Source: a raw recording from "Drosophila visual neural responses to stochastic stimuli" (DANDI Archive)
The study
The authors altered ion channel expression in single cell types of the fly's motion-detection circuit, to ask how the timing of excitatory and inhibitory inputs sets the speed tuning of motion detection. Direction-selective T4 cells (light edges) receive excitation from Mi1 and Tm3 and inhibition from Mi4 and CT1.

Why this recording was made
It is one of many recordings of how individual cell types respond to visual stimuli, with and without manipulation. This is a control female (Mi4_GC6f, no manipulation listed); another file in the set has cacophony RNAi in Mi4. Mi4 neurons in the optic lobe of a living fly express GCaMP6f (brighter when calcium rises; 930 nm excitation). One greyscale fluorescence panel, 195 frames over 59.69 s, about 0.31 s apart, each averaging 4 raw frames, so faster changes are blurred. Times assume 13 Hz; the file's series header says 3 Hz, taken to be an error. The clip is an excerpt (raw frames 5069-5848 of 11577), so 0 s is not the recording's start. Frames appear already motion-corrected, which can leave black margins and jumps; smoothed 1 px, fixed contrast, gamma 0.9. Scale, orientation and stimulus timing are not recorded. Horizontal stripes or uniform flicker are probably stray stimulus light.
Question for the movie: does Mi4 calcium fluorescence change during the clip, and if so where, when and how much?

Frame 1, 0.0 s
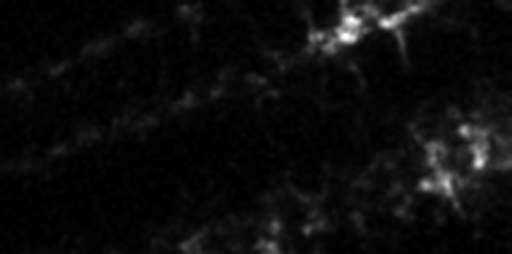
Mi4 neurons are columnar cells of the medulla, roughly one per visual column, so neighbouring cells sample neighbouring points in the fly's visual field. Earlier work shows that they depolarise to brightening with relatively slow, sustained responses and release GABA onto T4 dendrites in the deepest medulla layer. There, this delayed inhibition, offset in space from the Mi1 and Tm3 excitation, helps T4 favour one direction and tunes its preferred speed. Calcium entering through voltage-gated channels, probably including cacophony at the terminals, couples Mi4 depolarisation to release. GCaMP6f reports that calcium, so this control asks how unmanipulated Mi4 cells behave.

At the outset, Mi4 neurites form knotted clumps joined by fine processes. Two faint, roughly parallel beaded rows probably represent arbors of adjacent columns aligned within medulla layers, continuing toward the much brighter cluster; separate arbors form partly ring-like groups across a dark gap, where thin neurites are just resolved. Which layers these are cannot be told without orientation. The bright clumps are not necessarily more active: one frame cannot separate resting calcium from differences in GCaMP6f expression, neurite density or focal depth. With stimulus timing unknown, this frame is only a reference for later change, not a proven resting baseline.

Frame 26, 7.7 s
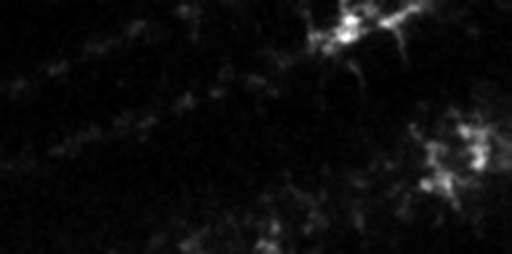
Mi4 calcium probably rises together in many arbors late in these 7.7 s, after first sinking. Most arbors dim slightly until about 4 s, then brighten within a few frames from about 6.2 s. By about 7 s the ring-like arbors, the bright cluster's core and its side branches are roughly 20-35% above their level just before, and the beads at both ends of the upper row and the clump at the far edge of the lower group gain about half or more. By 7.7 s part of the gain has gone. The cluster's limb and the rest of the beaded rows show no clear rise.

Almost every bright part of the tissue changes in the same direction while its outline holds. Calcium entry in many cells would do this; slipping through focus should brighten some neurites and dim others. The tissue-free background also starts to flicker around 6.8 s. If that is stray stimulus light, Mi4 is probably responding to a visual stimulus, depolarising and admitting calcium across many columns at once.

One rise is not proof of a response, since timing was not recorded. The finest neurites also come and go, which slight brain movement could explain. The early sinking could be calcium recovering from something before the clip, or slow drift.

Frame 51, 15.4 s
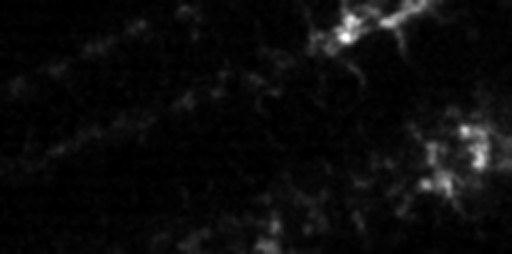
Mi4 calcium rises once more, briefly, and then rests. Between about 8.3 and 9.5 s several arbors brighten again, while the background is flickering. By about 10 s this has gone, and from then to 15.4 s the background is quiet and the ring-like arbors, both beaded rows and most of the lower arbors hold almost constant. The bright cluster's side branches sink furthest, to their lowest level so far by about 12 s, and stay there.

This pairing makes a visual cause more likely: fluorescence is raised while stray light, probably from the stimulus, reaches the detector, and is at its lowest and steadiest when it does not. Sustained Mi4 depolarisation would hold calcium up only while its input lasts, and GCaMP6f would report the fall within a second. The quiet seconds also give the best estimate so far of resting calcium, though a steady tonic component would be invisible.

The curved neurite below the bright cluster dims to about 12 s and is clearer again by 15 s, in the quiet period and with no matching change nearby. Slight movement of that thin process through focus fits this better than calcium.

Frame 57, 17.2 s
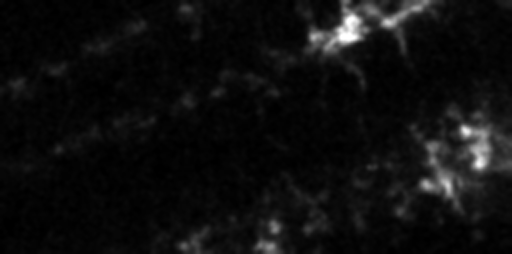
Mi4 calcium is rising in many arbors at once. From about 16.3 s, when the background flicker returns, the bright cluster's core brightens, and by 17.2 s it is nearly 40% above its quiet level and its knotted side branches have about doubled. The ring-like arbors gain 20-30%, the clump at the far edge of the lower group about 80%, and the far bead of the upper row almost doubles. The adjoining limb with its descending process does not join in, and any change along the rest of the beaded rows is lost in the noise.

The rise begins about 10 s after the one at 6.2 s, again with light that probably comes from the stimulus, so a repeating visual stimulus is the likeliest cause. A build-up over about a second suits Mi4, which is known to respond to brightening in a slow, sustained way. Because each cell samples a small part of visual space, the unequal gains may reflect how well the stimulus matched each receptive field, or differences in GCaMP6f level and compartment.

Brain movement is a weaker explanation. Arbors far apart brighten together, and no sideways displacement accompanies the onset, although a small change of depth at the cluster cannot be excluded.

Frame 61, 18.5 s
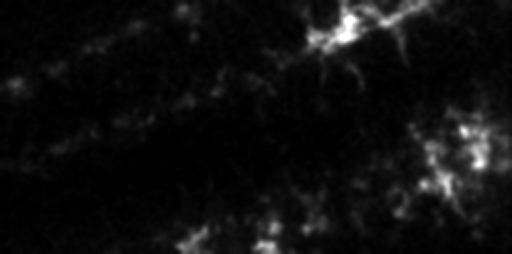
Mi4 calcium keeps climbing across the arbors to 18.5 s, so entry must be continuing. GCaMP6f would have faded by now after one brief influx; a rise that builds for about 2 s needs sustained depolarisation, as reported for Mi4 in other work (PMC12672718). By 18.5 s the cluster's core is about 40% above its quiet level, its side branches about 2.7-fold, and the ring-like arbors 25-45% up. The small loop beside the ring gains about 75%, the bead at the near end of the upper row doubles, and the far bead of that row and the clump at the edge of the lower group reach roughly three times their quiet level. Part of the core is at display white, so its true rise is probably larger.

The response is widespread but not universal: the limb and its descending process stay flat. Such differences suit columns that see different parts of the stimulus, or parts of a neuron that load different amounts of calcium.

The ring, the upper-row bead and the edge clump keep their outlines while brightening, which favours calcium. Dim processes, such as the small loop, become easier to see simply because they are brighter. The core and side branches do change shape slightly, so a little refocusing there is likely on top of the calcium rise.

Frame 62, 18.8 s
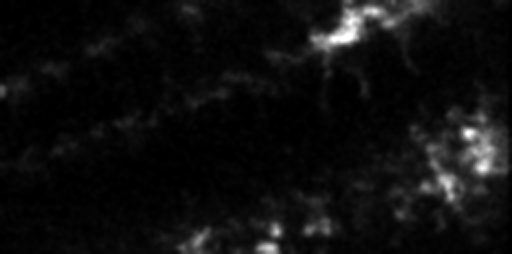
The brain most likely jolts here, in the middle of the Mi4 response, so this single step should not be read as a calcium change. Within 0.31 s, arbors across the whole field change outline in opposite ways. The bright cluster's core and adjoining limb merge into a thicker band while the limb's descending process fades. The thin process below the core lengthens, and part of the lower beaded row becomes more continuous. Among the ring-like arbors, one upper varicosity looks rounder and brighter, while the small loop and the fine tail below the lower clump nearly vanish.

Calcium would brighten or dim a neurite without redrawing its shape. A shift in depth with some sideways displacement (a dark margin from motion correction appears beside the ring) explains the step better. It looks quite unlike the preceding two seconds, when nearly all arbors brightened together and largely kept their outlines.

The jolt therefore does not undo the evidence for calcium entry. The cluster, the far bead of the upper row and the clump at the edge of the lower group all remain far brighter than in the quiet period, so Mi4 calcium is probably still high beneath the movement.

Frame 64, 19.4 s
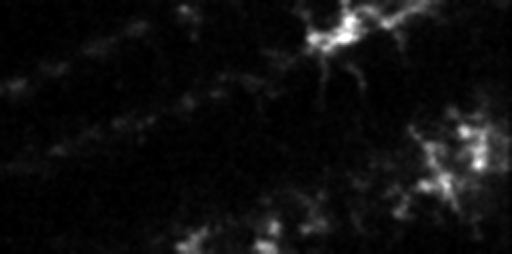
Mi4 calcium probably remains high while the brain slides back toward its earlier position. The return is graded: at 19.1 s the fine tail below the lower ring clump begins to reappear, and by 19.4 s it is distinct. By then the bright cluster's core has narrowed, its adjoining limb is a thin, separate neurite again, and the dark motion-correction margin beside the ring has gone.

As the outlines recover, the brightness does not return to its quiet level. At 19.4 s the core is still about 30% above that level, the ring 20-45%, the cluster's side branches nearly threefold, and the edge clump of the lower group about threefold. These gains match those just before the jolt, which is what continued calcium entry would give; a brain returning to its old depth should have taken the gains away.

The small shifts within single arbors, such as the ring's upper varicosity dimming while the thin neurite opposite sharpens, still fit movement. The limb is an exception: it and its descending process are now dimmer than before the jolt, by refocusing or by a true fall, which cannot be told apart.

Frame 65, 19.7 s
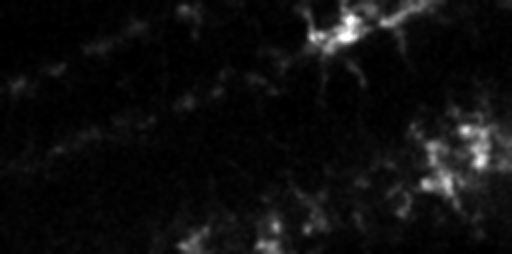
Mi4 calcium is probably starting to fall. Between 19.4 and 19.7 s most of the responding arbors dim slightly together: the bright cluster's core and side branches, the ring's lower clump, the small loop, the far bead of the upper row and the clump at the edge of the lower group. All are still well above their quiet level, from about 25% for the core to well over twofold for the side branches and edge clump, so the cells have not finished responding. The ring's near limb, if anything, is a little brighter, so the columns are not strictly in step.

The tissue is now almost back where it was before the jolt. Small changes of outline continue, with the ring's thin outer neurite breaking into beads and the small loop sharpening into a curved hook, so some settling in depth remains. A shared dimming during such settling fits falling calcium better than defocus, which would strike unrelated arbors in different directions, but one step of 0.31 s is too short to be sure.

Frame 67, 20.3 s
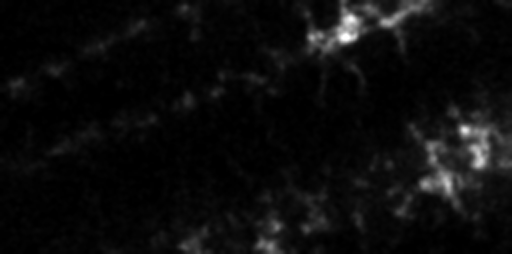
Mi4 calcium falls across most arbors over these 0.6 s, the first clear shared decay. The bright cluster's core drops from about 25% to under 10% above its quiet level, the side branches lose about half their gain, the ring's arbors fall by a tenth or more, and the clump at the edge of the lower group loses most of what it had gained. GCaMP6f could follow a fall this fast if calcium entry eased.

The jolt has largely passed: the tissue's overall pattern again matches that of the quiet frames, so the shared dimming cannot be laid mainly to movement. Thin parts do still change, as the side branches separate into knots, the small loop loses its hook and the ring's outer neurite rejoins into a line. Side branches thin out partly because, as they dim, their faintest stretches sink into the background.

The background is still flickering, so if this is stimulus light the cells are dimming before the stimulus ends. Adaptation, or a change of pattern within the stimulus, could do that. The limb beside the core is also about 20% below its quiet level; Mi4 receptive fields have an antagonistic surround (PMC12672718), so inhibition there is possible, but it fell with the jolt and may simply be out of focus.

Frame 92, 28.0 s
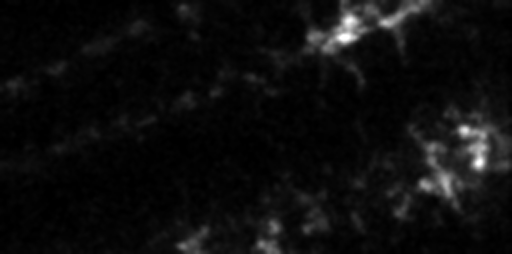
Mi4 calcium drains to its resting level and then rises a third time. After a brief rebound near 21.2 s, clearest in the far bead of the upper row, most arbors decline through about 25 s while the background is quiet. From 26.2 s, as the background flicker returns, they brighten together again: the bright cluster's core by 20-25%, its side branches by about a third, the ring's near limb by about a quarter, the clump at the edge of the lower group by more than half, while the upper row's far bead almost doubles. The gains are still present at 28.0 s.

Rises began near 6.2, 16.3 and 26.2 s, so they recur about every 10 s, each with light that probably comes from the stimulus. Mi4 cells driven by a repeating visual stimulus would behave like this; drifting focus should not keep such time. The present rise also comes without a jolt, with outlines steady.

It is weaker than the one at 16-19 s in the cluster's side branches and in the ring's far limb, so trials may differ, or the jolt may have added to the earlier one. The limb beside the core recovers from its fall and does not join in.

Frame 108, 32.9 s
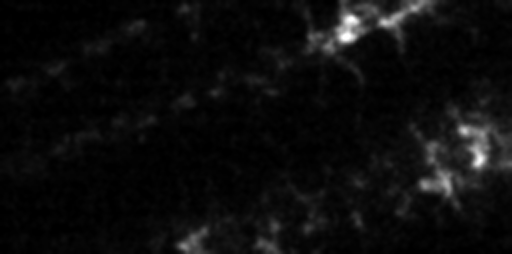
Mi4 calcium stays raised until about 31 s and then falls as the flicker stops. From 28.0 to 30.5 s the bright cluster's core and side branches, the ring's near limb, the small loop and the far bead of the upper row hold above their resting level, with ups and downs. The flicker ends near 31 s, and by 32.9 s the side branches, the ring, the small loop and the far bead are back near rest. The dimming of the middle lower arbors and the loop belongs to this decay, and their outlines become harder to follow because they are fainter. The core lags behind and is still somewhat raised.

A response that lasts about 5 s and ends with its stimulus is what sustained Mi4 depolarisation should give, and it would keep GABA release onto T4 raised for as long as the input lasts.

The clump at the edge of the lower group does not follow: it climbs through 28-32 s and remains bright after the others have dimmed. Slow drift of that arbor into focus, or tonic calcium in its own columns, could explain this.

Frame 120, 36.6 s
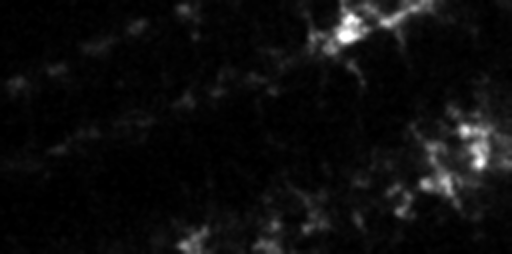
Mi4 calcium rests until about 36.0 s and then rises across many arbors at once for the fourth time. At 36.3 s, about 10 s after the last onset, the ring's arbors, the small loop and the middle lower arbors brighten together, and the far bead of the upper row almost doubles. By 36.6 s the bright cluster's core is nearly 30% above rest, the side branches and the ring's near limb about 20%, and the loop more than doubles. The lower beaded row is too faint for a change of this size to be seen.

The same arbors rise on each occasion, at intervals of about 10 s, which points to repeated visual drive of the same Mi4 cells. The background flicker resumes at about the same time. The small loop gains visible knots because its dim parts rise out of the background, so its clearer structure need not mean movement.

The limb and its descending process dim as the core brightens, by 10-25%. A small shift in depth could do this, or inhibition of that cell by the stimulus in its surround; the movie cannot decide. As the ring and the loop are too far from the limb to share one local refocusing, calcium remains the better explanation for the general rise.

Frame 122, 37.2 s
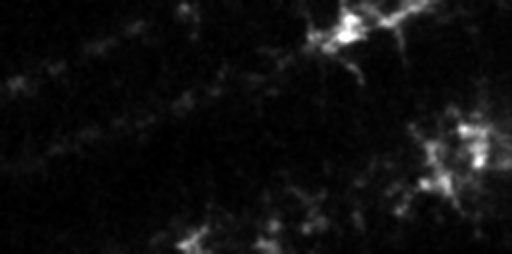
Mi4 calcium continues to rise through 37.2 s in most responding arbors. The bright cluster's core reaches nearly 40% and its side branches about two thirds above rest, the ring's near limb about 60%, and the far bead of the upper row nearly threefold. The curved neurite below the cluster, almost doubled at 36.9 s, can now be traced closer to the cluster. The cells are thus still being driven about a second after onset, as a slow, sustained Mi4 response should be.

The small loop behaves differently: after more than doubling at 36.6 s it is already falling. Its columns may have received a shorter stimulus, or part of it may be slipping out of focus. Responses that peak at different times in different columns would be natural if a pattern crossed the visual field, but this is a guess without the stimulus record.

The limb and its descending process, dimmed at 36.6 s, return to their resting brightness. The limb's recovery while the core brightens shows that not every arbor follows one signal, and a small movement in depth could account for it. Such movement does not explain gains shared by the core, the ring and the upper row.

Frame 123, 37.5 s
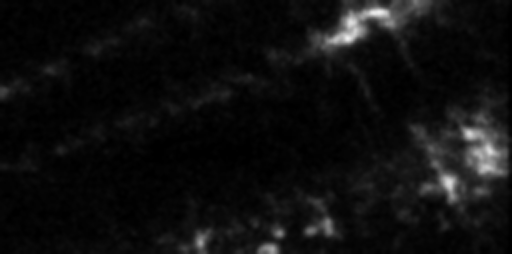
The brain most likely jolts again here, carrying the Mi4 arbors through the focal plane while their response is near its height. Within one 0.31 s step the bright cluster's core and limb merge into a thicker band, the lower beaded row becomes more continuous, and a dark motion-correction margin returns beside the ring. These are the same combined changes as at 18.8 s, so the tissue has probably been carried to a similar depth twice. Both jolts fell during a calcium rise, about 2.5 and 1 s after its onset. Muscle contraction in the living fly, perhaps as a reaction to the stimulus, could pull on the brain this way, but that is a guess: the rises near 6 and 26 s came without one.

Gains and losses sit side by side. The curved neurite gives way to a fainter, straighter and longer process, and the small loop and tail below the ring nearly vanish, while the ring's near limb loses its upper part and its lower clump brightens. Changes in this one frame therefore say nothing about calcium by themselves, but most arbors remain brighter than at rest, so the response is probably still in progress.

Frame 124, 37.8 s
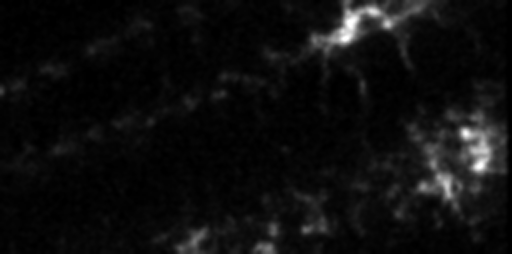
The Mi4 arbors recover about half of the displacement within this single 0.31 s step, so the 37.5 s change was a brief jolt and not a calcium response. The bright cluster's band begins to separate again, though core and limb are still joined in a thick arch as they were at 18.8 s. The limb's descending process is clearer near its origin, the curved neurite returns, and a faint short process reappears below the core. The lower beaded row breaks back into beads. The pace of recovery is much like that after the first jolt.

The ring's far limb resolves into bright varicosities while the near limb's lower clump spreads and regains its tail. Calcium entry would not sharpen and redraw the neurites in this way. The merging at 37.5 s could be partly depth and partly smearing during that averaged frame. The dark margin persists beside the ring, so some sideways displacement remains.

Beneath the movement the arbors are still brighter than at rest, the ring by about 30% and the upper row's far bead by about 80%, so Mi4 calcium has probably not yet fallen.

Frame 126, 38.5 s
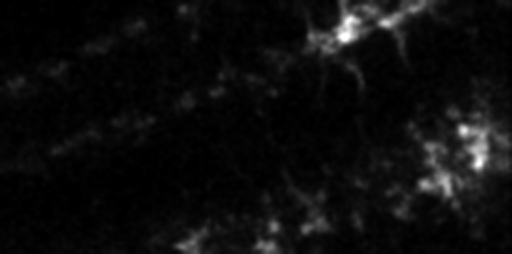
Mi4 calcium stays raised as the brain finishes settling over these 0.7 s. At 38.5 s the ring's arbors are still about 15-25% above rest, the small loop about 40% and the far bead of the upper row about 60%, while the bright cluster's core has kept only a small gain. The level is lower than just before the jolt, so the response has relaxed from its peak without ending, and the background flicker continues.

The movement is nearly over. The dark margin beside the ring narrows and is gone by 38.5 s, and the tissue's pattern is close to its usual one about 1 s after the jolt: a quick partial rebound followed by slower settling. The bright cluster's arched limb straightens and dims where it met the core, while the side branches open into a mesh. The curved neurite joins the cluster more clearly as the short process beside it fades. These redrawn outlines are refocusing, not calcium.

The limb remains almost 20% below its resting brightness, as it was after the first jolt, so it may settle slightly out of focus each time; reduced calcium in that neurite is the alternative.

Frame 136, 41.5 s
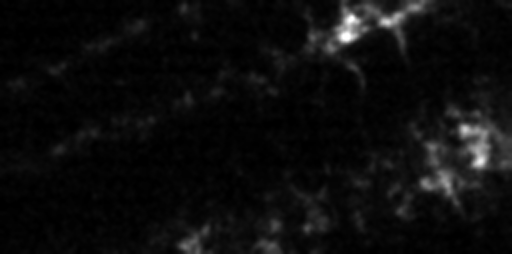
Mi4 calcium remains raised until about 40.9 s and then falls together across the arbors. Between 39 and 41 s the bright cluster's core sits 10-20% above rest, the ring 15-35%, the small loop 35-60% and the far bead of the upper row roughly double. From 40.9 to 41.5 s nearly all of this is lost: the side branches, the ring's near limb and lower clump and the far bead return to rest, and the core keeps only a few per cent. The background flicker stops at the same time.

This is the cleanest ending so far, because the tissue is steady and its outlines do not change. A shared fall over about 0.6 s is what GCaMP6f should show when Mi4 depolarisation stops and calcium is cleared. The response has lasted about 5 s, as long as the flicker, so the cells seem to follow their input for its whole duration and not only at its onset.

The patchiness seen at 41.5 s, with the side branches and middle lower arbors faint and the far-limb varicosities less so, mirrors how much each had gained. The clump at the edge of the lower group dips around 39-40 s on its own, which suggests a local change in focus or a separate input.

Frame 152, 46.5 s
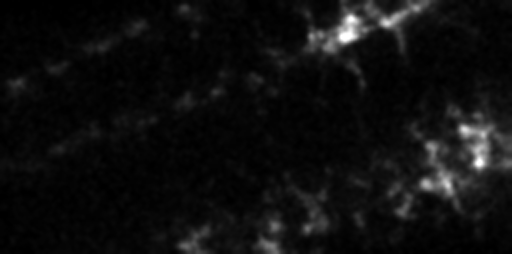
Mi4 calcium rests for about 4.5 s and then rises for the fifth time. From 41.5 to 45.8 s the background is quiet and the responding arbors stay close to their resting level, with none of the redrawing seen at 18.8 and 37.5 s. At 46.2 s, in the same frame as a large step in background light, the small loop and the cluster's side branches begin to brighten. By 46.5 s the loop has gained almost 90%, the side branches about 40%, the ring's near limb and lower clump about 20%, and the bright cluster's core about 15%, while the far bead of the upper row has more than doubled. The limb does not take part.

The onset again comes 10 s after the last, and again with light that probably comes from the stimulus. Repeated, timed and shared brightening of the same arbors is hard to produce by drift in depth, so visually driven calcium entry in Mi4 is the better reading. The ring's near-limb knot looks more compact mainly because its centre is brighter.

How quickly the loop leads the others suggests that its column sees the stimulus first or responds more strongly, but a lead of one frame is too short to rely on.

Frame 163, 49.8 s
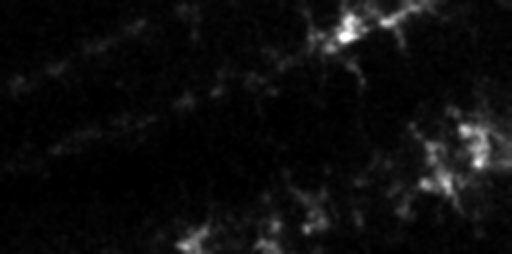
Mi4 calcium holds a raised plateau for almost 3 s and then falls, with different arbors ending at different times. The bright cluster's core stays 15-25% and its side branches 40-60% above rest from 46.8 to 48.9 s, and the ring's near limb gains up to about 40% at 48.3 s. The small loop is fading by 47.7 s, whereas the far bead of the upper row stays at two to three times rest until 48.3 s and falls by 49.2 s. The side branches are back at rest at 49.8 s. The clump at the edge of the lower group and a middle lower clump rise late, the former doubling by 49.8 s.

Throughout this plateau the responding arbors keep the outlines they have at rest, so this is the clearest evidence that they brighten by calcium entry and not by refocusing. A plateau of seconds needs continued depolarisation. The staggered endings and the late risers would suit columns that meet different parts of the stimulus at different times, though cell-to-cell differences in adaptation are also possible.

The ring's large far-limb varicosities gain only 5-15%. They may be nearer to saturating their indicator, or less driven; the movie does not say which.

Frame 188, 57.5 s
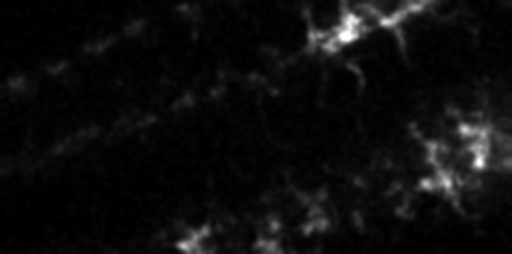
Mi4 calcium falls to rest and then rises for the sixth time. A last, smaller bout around 50.5-51.1 s, strongest in the curved neurite and the far bead of the upper row, ends as the background flicker stops. By about 52 s most arbors are near rest, and they stay there to about 55.7 s; the dimness of the middle lower clumps in this stretch belongs to that resting state. At 56.3 s the arbors brighten together, and by 57.5 s the bright cluster's core is about 15% and its side branches about two thirds above rest, the clump at the edge of the lower group about 80% and the far bead of the upper row nearly doubled. The ring gains only 5-15%, less than before.

The interval from the last onset is again about 10 s, so the response recurs in step with the probable stimulus. A smaller gain in the ring could mean that its cells have adapted, or that the stimulus differs from one presentation to the next.

The tissue slid slightly sideways around 55.1-56.0 s, without the redrawing of a jolt. It has returned by the time the arbors are bright, and no clear brightening came with the slide itself, so it does not account for the rise.

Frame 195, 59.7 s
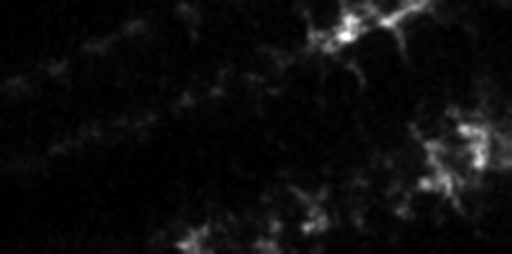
Mi4 calcium peaks and is falling again as the clip ends. At 57.8 s the far bead of the upper row is nearly threefold above its resting level and the bright cluster's side branches about half as bright again; by 59.7 s the core and the ring are back at rest and the side branches keep about a fifth. The middle lower arbors and the clump at the edge of the lower group stay bright to the end, by about 65% and 40%. Small changes in the thinnest neurites continue, and slight refocusing may explain those.

Across the minute, six shared rises began near 6, 16, 26, 36, 46 and 56 s, each during background flicker that is probably stray stimulus light. Between them the arbors returned most of the way to rest. These unmanipulated Mi4 cells therefore very probably responded to the stimulus with calcium entry lasting seconds, as sustained ON cells should. The brain jolts near 18.8 and 37.5 s redrew outlines for about a second each and must be excluded when response size is measured.

Stimulus records and a movement-insensitive reference signal would still be needed to show which feature of the stimulus drove the cells, and to measure the true amplitude.

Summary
Mi4 neurons are columnar medulla cells. Earlier work shows that they respond to brightening in a slow, sustained way (PMC12672718) and release GABA onto T4 dendrites (PMC5435463), and this delayed inhibition helps set direction and speed tuning. GCaMP6f reports the calcium that accompanies their depolarisation.

In this control fly, calcium very probably rose six times in a minute, near 6, 16, 26, 36, 46 and 56 s. Each time the bright cluster's core and side branches, the ring-like arbors, some of the lower arbors and beads at the ends of the upper row brightened together, mostly stayed raised for seconds, and then fell. The background flickered during each rise and was quiet between them, so a stimulus repeating about every 10 s is the likely cause. Two brain jolts, at 18.8 and 37.5 s, fell inside the second and fourth rises and redrew outlines for about a second. The cluster's limb and most of the beaded rows showed no clear response.

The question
Yes: Mi4 fluorescence changes, repeatedly and in many arbors. Against the preceding rest, the six rises were about 15-40% in the cluster's core, 25-125% in its side branches, 10-50% in the ring's arbors, and 50-150% in the far bead of the upper row. The clump at the edge of the lower group gained about 35-130%, and the small loop anything from none to about double. These are lower limits for the core, part of which reaches display white. Across a rise nearly all bright tissue brightens (86-94%) and largely keeps its shape, whereas in the jolts gains and losses mix and shapes are redrawn, so calcium explains the rises and movement the jolts. The background light hardly changes on average, so it cannot supply the gains. Over the whole minute the cluster and lower ring return close to their starting level. The ring's far limb (mostly in the first 15 s) and the edge clump end with higher resting levels, by drift in focus or tonic calcium. Without a reference signal, some contribution of depth remains possible.

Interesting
1. Fluorescence and background flicker share a 10 s rhythm. Another control fly shows a similar flicker with a smaller rise, and a third shows dimming during it, so the sign may depend on what each field of view sees or on the layer imaged. The rhythm is clear; that the flicker is the stimulus is very likely but not recorded. Aligning the traces to the stimulus log would test it.

2. Arbors differed in time course. At 46-50 s the small loop peaked first, the upper row's far bead held for about 2 s, and the edge clump rose last. A pattern reaching neighbouring receptive fields in turn could do this, as could different adaptation. I have moderate confidence that the timing is real. Mapping each arbor's receptive field would decide.

3. Both jolts came 1-2.5 s after a response began, but four responses had none. The fly may sometimes react to the stimulus with a muscle contraction that pulls on the brain. I am confident of the movement, but its cause is a guess. Filming the fly, with a calcium-insensitive red fluorophore in Mi4, would test this and clean the traces.

